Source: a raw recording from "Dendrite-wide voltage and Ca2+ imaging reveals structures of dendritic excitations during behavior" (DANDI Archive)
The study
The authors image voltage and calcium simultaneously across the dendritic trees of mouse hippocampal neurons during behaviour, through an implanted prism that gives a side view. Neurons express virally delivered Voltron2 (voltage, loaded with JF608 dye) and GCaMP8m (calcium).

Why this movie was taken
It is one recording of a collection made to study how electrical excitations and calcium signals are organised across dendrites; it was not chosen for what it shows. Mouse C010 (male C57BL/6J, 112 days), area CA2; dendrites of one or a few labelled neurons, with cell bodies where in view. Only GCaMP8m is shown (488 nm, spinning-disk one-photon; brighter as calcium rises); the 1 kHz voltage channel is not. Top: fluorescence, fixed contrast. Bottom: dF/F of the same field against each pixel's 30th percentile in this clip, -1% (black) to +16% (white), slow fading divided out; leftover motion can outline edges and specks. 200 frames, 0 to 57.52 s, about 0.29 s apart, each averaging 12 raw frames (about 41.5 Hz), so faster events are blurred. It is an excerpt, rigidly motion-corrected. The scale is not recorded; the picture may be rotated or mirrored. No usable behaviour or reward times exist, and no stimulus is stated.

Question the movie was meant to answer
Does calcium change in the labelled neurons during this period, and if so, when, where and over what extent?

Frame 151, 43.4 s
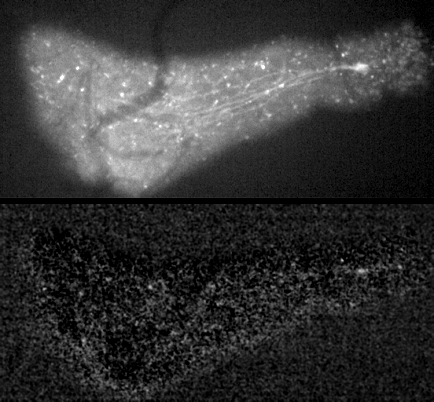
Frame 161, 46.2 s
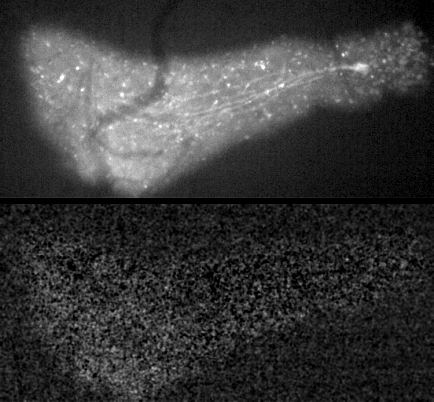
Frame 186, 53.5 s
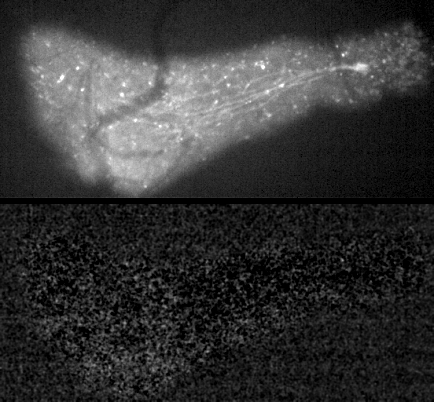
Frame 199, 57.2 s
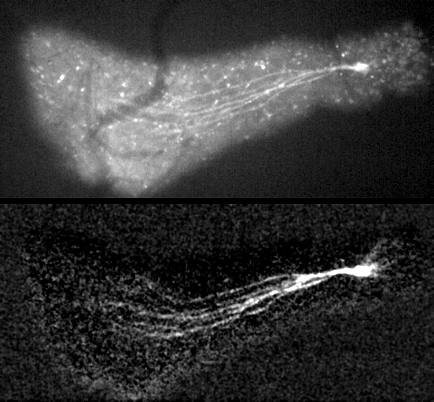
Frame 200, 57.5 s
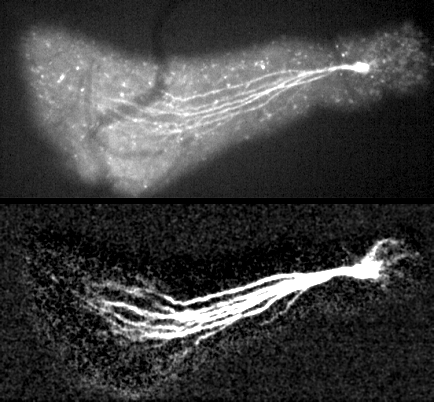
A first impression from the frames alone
One calcium event builds over three frames and fills nearly the whole arbor, unlike four brief soma-weighted bursts. Seen: the soma and main dendrite light at 56.9 s, the daughters reach the vessel at 57.2 s, and at 57.5 s almost every branch saturates. The notes put the soma at about 17% then at least 50% above baseline, and branches near and past the vessel at about 3% then 13%. Earlier bursts were fading by the next frame. Neighbouring puncta and processes do not join, so the event is largely confined to this cell. Known: CA2 pyramidal neurons have strong calcium buffering and extrusion compared with CA1 and CA3, so large dendritic loads are less expected. Inference: a plateau or prolonged complex spike with regenerative dendritic calcium or NMDA-receptor entry. A long accelerating spike train is the plainer alternative. The clip ends on the rise.

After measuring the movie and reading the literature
A strong calcium event reaches nearly every branch
In a behaving mouse, one hippocampal neuron that had shown four short calcium signals fading along its dendrites showed one much larger signal that filled almost the whole visible tree, with extra calcium in most but not all of its far branches.

What cannot be decided here comes first. Whether this is a plateau, a complex spike or dense firing needs the 1 kHz voltage, the native-rate calcium and the frames after the clip. None is available, and the clip stops on the rise.

What is seen is one extended event against four earlier bursts in one CA2 neuron. The two larger bursts raised soma and trunk by 17-22% but the daughters near and past the vessel by at most 2.3%. In frame 199 the soma was no brighter than in frame 53 (23.5 against 22.0%), yet the three distal bins rose 5.2, 6.0 and 3.9%. In frame 200 the trunk reached 93%, the distal bins 25, 22 and 13% and basal dendrites 29%; neighbouring puncta and tissue moved under 0.5%, and registration residuals were at most 0.1 px.

The first reader's refutation test can be run in part on calcium. A scaled copy of earlier bursts predicts basal and proximal signal within about 20% but underestimates the pooled distal signal in 24 of 24 combinations of template, reference and frame, z 3.2-10.9, by 2.4- to 4.5-fold in frame 200. Split by branch, three of five clearly exceed, one weakly, and the uppermost, which already responded in the brief bursts, does not. The event is therefore not uniformly supralinear.

Could the data handling have made this? Motion, focus and display clipping cannot. Averaging 0.29 s and ending on the rise could favour fast thin dendrites; that frames 199 and 200 share a profile, and that one thin branch lacks the excess, argue against it but do not exclude it.

Elsewhere, large events with wide extent recover in 4 of 5 movies opened. A same-cell contrast is clear in 1 of 5: in C009, among the ten largest of 19 events, three are extended and seven fade. C018 is weak, rec_16245447 shows wide small events, which speaks against a general switch, and C015 is not testable. I withdraw C016 as a contrast: its fading event is a second neuron.

The nearest paper opened, PMC13475495, describes global calcium events and distal decoupling in CA3 in vivo. Distal calcium above a critical firing rate is known in layer 5. CA2 spine buffering does not make strong firing with large calcium surprising. What is left as new is the cell type only, and the source preprint, which I could not open, probably covers it. Verdict: the observation is real, the regenerative mechanism is unproven, and the event is of a known kind.

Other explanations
1. Frequency-dependent backpropagation without a plateau: about 35%, compatible with everything seen. In L5 cells reliable distal signals need somatic firing above about 50 Hz (PMC6974354).
2. Linear summation of ordinary spikes, with averaging and excerpting distorting the profile: about 12%. Frames average 0.29 s; f199 may catch a dense late onset and f200 is cut on the rise, when thin dendrites lead the soma, whereas f53 and f149 average rise plus decay. For: the cut prevents a whole-event comparison. Against: f200 keeps the f199 profile, the uppermost branch does not show the excess although equally thin (inference), and rising and falling frames in C009 have similar ratios (0.22, 0.26). Not fully excluded.
3. Indicator nonlinearity or proximal saturation: about 7%; cannot explain f199, where the soma equals f53.
4. Motion, focus, bleaching: <1%.
5. Damage or spreading depolarisation: about 3%; tissue is flat, but recovery of this event is not seen.
6. Distal initiation: open. A distal spot rose about 5% in f52 and 4% in f53, one frame before and during a burst; single case. No lead is resolved in f198-200, although dist3 is at z 4.6 in f198.

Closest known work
Nearest: PMC13475495 (opened). In vivo CA3 cells show slow, large, global calcium events in soma, apical and basal dendrites, called putative plateaus (68 events in 17 cells), and distal amplitudes that are not scaled copies of the soma. Same: kind of event and distal decoupling. Differs: CA3, two-photon, complete events. Left as new: only the cell type, CA2, with one incomplete event and no voltage.
PMC6974354 (passages): L5 events attenuate towards the tuft; distal signals need >50 Hz somatic firing. Cortical cells.
PMC3693071 (passages): supracritical bursts in awake rat prefrontal cortex.
PMC4270080 (passages): CA2 dendritic Na+ spikes in slices; the passages read show no in vivo arbor-wide calcium.
PMC6001268 (passages): small CA2 spine transients through buffering and extrusion; spines, so it does not make this event surprising.
PMC6478939, PMC8612760 (search results only): CA3 bursts and calcium spikes.

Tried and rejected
Withdrawn from my first version: C016 as a same-cell contrast. Its f174 pattern correlates -0.19 with f137 and peaks at another soma; f141-142 are soma-lagging decay frames. Also withdrawn: '7-9-fold' as the headline; the pooled excess is 2.4-4.5-fold.
First geodesic analysis failed (whole-field mask, NaNs), repaired in a check. Bursts 60 and 73 are too weak distally for a profile (z <=2.6); adding them lowers but keeps the excess. A strict amplitude threshold fails: C009 f64 and f110 both about 23% near-soma, ratios 0.13 and 0.62, though f110 lies within a longer event. In C009 the ratio does not rise steadily with amplitude below 25% (0.26, 0.14, 0.22, 0.21).

